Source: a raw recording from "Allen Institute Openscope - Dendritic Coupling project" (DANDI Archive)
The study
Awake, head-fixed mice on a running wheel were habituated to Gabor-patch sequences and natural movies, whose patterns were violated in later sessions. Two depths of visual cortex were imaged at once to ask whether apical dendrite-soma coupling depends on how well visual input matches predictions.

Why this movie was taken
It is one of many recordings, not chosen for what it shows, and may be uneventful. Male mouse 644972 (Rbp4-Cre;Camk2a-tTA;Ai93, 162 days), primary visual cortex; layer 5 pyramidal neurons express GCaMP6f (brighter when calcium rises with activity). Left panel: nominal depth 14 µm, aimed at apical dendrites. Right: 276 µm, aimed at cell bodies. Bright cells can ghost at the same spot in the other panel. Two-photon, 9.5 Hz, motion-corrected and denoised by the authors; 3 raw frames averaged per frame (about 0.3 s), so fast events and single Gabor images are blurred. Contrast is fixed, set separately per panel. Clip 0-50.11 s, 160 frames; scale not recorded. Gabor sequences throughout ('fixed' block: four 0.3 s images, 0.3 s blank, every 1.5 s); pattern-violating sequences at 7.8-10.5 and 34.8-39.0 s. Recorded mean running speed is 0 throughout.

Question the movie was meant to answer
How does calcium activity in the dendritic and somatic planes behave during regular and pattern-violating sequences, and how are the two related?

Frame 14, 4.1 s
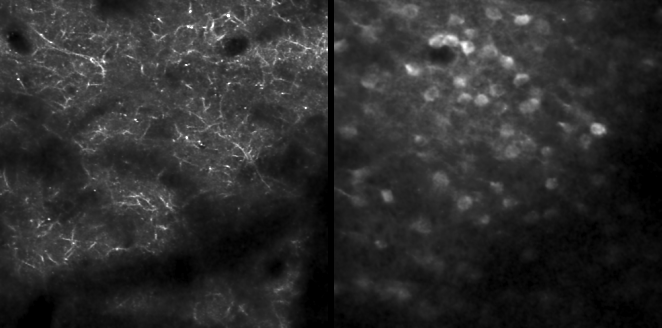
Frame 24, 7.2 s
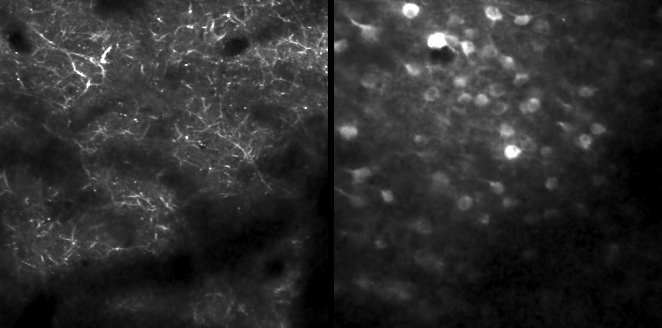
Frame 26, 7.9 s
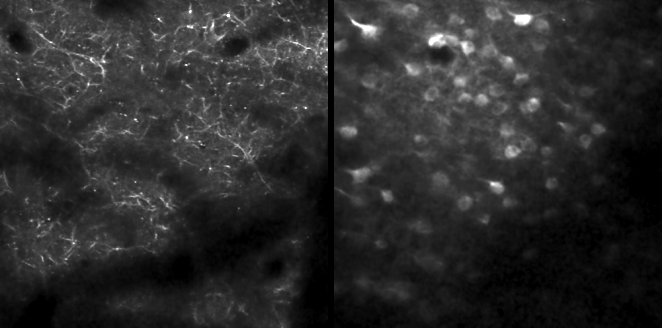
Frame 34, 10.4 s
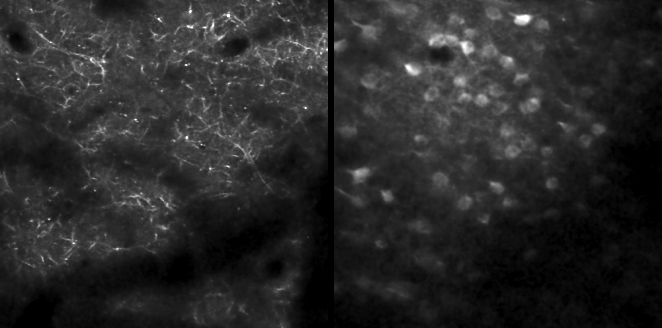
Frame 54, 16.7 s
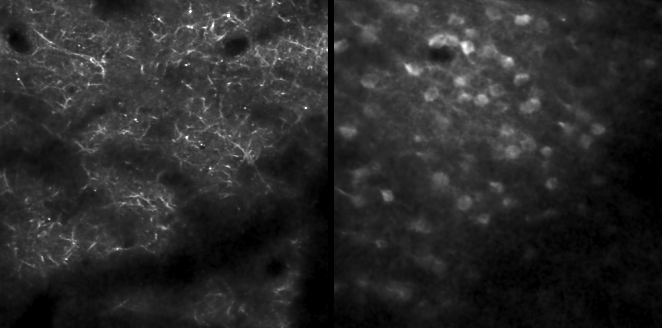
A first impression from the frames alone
Somatic processes and best soma-tuft pairs share one oblique direction, suggesting tilted apical trunks. Seen: several processes that light with their somata (edge cell at 4.1 s, processed cell at 7.9 s, border cell at 12.6, 26.2 and 48.5 s) run obliquely toward the same corner, the one where the long dendrite lies in the tuft plane. The two best candidate pairs (lower-cluster soma with forked end, mid-group soma with branches beside it) are offset in that direction by similar amounts, judged by eye. Inference: apical trunks may be tilted to the optical axis, displacing every tuft by a common vector. If so, parents of the junction branches would lie in the dark, unlabelled-looking corner of the somatic plane, which could explain strong tuft events with no visible soma, and the border and upper-margin cells would have tufts outside the field and be poor parents. This would give a spatial rule for pairing that timing alone lacks.

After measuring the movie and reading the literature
One sideways shift links cell bodies to tufts
In one mouse, 15 of 47 testable cell-body recordings from three sessions flashed together with a dendrite branch about 100 pixels up and to the left, several times more than chance, which fits neurons whose main dendrites all lean one way, although no depth scan was available to show the lean itself.

Three tests the tilt claim needs could not be run: no z-stack to show a slanted trunk, no traced trunk to prove that a pair is one neuron, and no record of how the two beams were aligned. What follows shows a shared displacement; tilt is an inference.

Layer 5 pyramidal neurons send an apical trunk toward the brain surface, where it opens into a tuft. Seen straight down the trunks, each tuft would lie above its own cell body. In mouse 644972 it does not. Using a vector learned only from the other two sessions, 15 of 47 testable soma-recordings had a matching branch up-left of them, about 100 px away, against about 1.8 expected. The hits came from 15 distinct event frames. With no vector imposed, 15 of 29 best partners fell within 40 px of the held-out vector, and in the main movie equal-length vectors in other directions found few partners.

The individual pairs are weaker than the pattern. Only 3 of 15 share two or more separate events. Of eight cells compared between sessions, two kept the same branch within 5 px, one within 31 px and five did not.

Processes in the somatic plane support tilt only in the main movie: 13 of 23 non-horizontal ones point up-left, near the pair direction. At age 161 days processes and pairs disagree by over 60 degrees. The reader's edge cell shows no process.

Two of the reader's predictions hold in part. Cells whose tufts should be out of view are poorer parents, clearly in two sessions and weakly in one. At 161 days a soma in the dark corner repeatedly fires with branches up-left of it, but the junction's parent in the main movie stays unresolved.

Two of three other mice have significant up-left vectors of their own; one does not. Their processes are not polarised, so a beam offset remains a serious rival.

Averaging three raw frames widens coincidence to 0.3 s, fixed contrast clips bright cells, and denoising may smear signals. These can create false pairs or horizontal streaks, but not a displacement that predicts partners across sessions. Separate motion correction of each plane could add a constant offset. The short excerpts explain why most cells offer one event.

The nearest paper opened, PMC6974354, linked soma and tuft by tracing single neurons. What is left as new is modest and practical: a displacement from activity that narrows which tuft belongs to which cell in this mouse. Aligned apical dendrites are ordinary anatomy.

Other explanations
1. Fixed lateral offset between beams or separately motion-corrected panels, trunks vertical. For: significant vectors in two other mice also point up-left; processes there are not polarised. Against: main-movie processes agree with the pairs; vectors are longer where planes are further apart (about 86-102 px at about 262-276 um; 121-194 px at 326-338 um). But the third other mouse, at 333 um, has no significant vector, so the trend is weak. Not testable here. Probability as main cause 0.25; both may act.

2. Chance from sparse events or cell layout. Against: shuffled positions, held-out vectors, collapsed co-active cells and distinct event frames. Many single pairs could still be coincidental. Probability for the whole pattern 0.04.

3. Crosstalk. It falls at zero displacement and was excluded within 28 px. Below 0.01.

4. Scan or denoising streaks. Explain the horizontal process bias in every movie, not the pair displacement. 0.03.

5. The dark corner is unlabelled. It lies partly under the surface vessel and beyond, and contains active somata; shadowing is the better inference.

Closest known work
Nearest opened: PMC6974354 (passages). V1 layer 5 soma, trunk and tuft imaged semi-simultaneously and highly coupled; neurons followed along the trunk and reconstructed from a z-stack. Same: soma-tuft coincidence. Differs: single neurons traced anatomically; no population displacement vector in the passages read. Left as new: a displacement estimated from activity across many cells and checked between sessions.

PMC10192216 (passages) and PMC10860604 (passages): predecessor data, same Cre line; somata and dendrites not from the same neurons.
PMC13537764 (passages): layer 5 tufts and somata in frontal cortex; no displacement matching in the passages read.
PMC5440592 (abstract only): pyramidal apical dendrites share an orientation toward the surface, the anatomy that makes a common tilt expected.

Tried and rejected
- Structure-tensor fibre angle as sole evidence: horizontal bias in all six movies.
- Time-shift null: too lenient for sparse bursts. Under it the age-154 d map peaked at (92,172), not up-left; the later stricter maps did not.
- Averaged correlation map with shuffled positions: not significant map-wide in the main movie (p=0.71), significant at 161 d (p=0.027) and 154 d (p=0.007), not in the three other mice (p=0.32, 0.21, 0.88). The counted-hits test was adopted after seeing this, so the held-out test is the one to trust.
- The soma (169,57) and long dendrite (34,30) pair at frame 137, offset (-135,-27), does not fit the vector; several somata fire then.
- Junction parent in the main movie: a dim soma at (278,248) rises at frames 75-76, offset about (-33,-90), but is as bright at frame 23, which is not among the ten brightest junction frames; nothing clear at frames 105 and 114. Unresolved.
- Second vector estimate for mouse 698808: (-110,-160) with all somata but (-130,-100) after collapsing co-active ones, so its vector is poorly fixed.

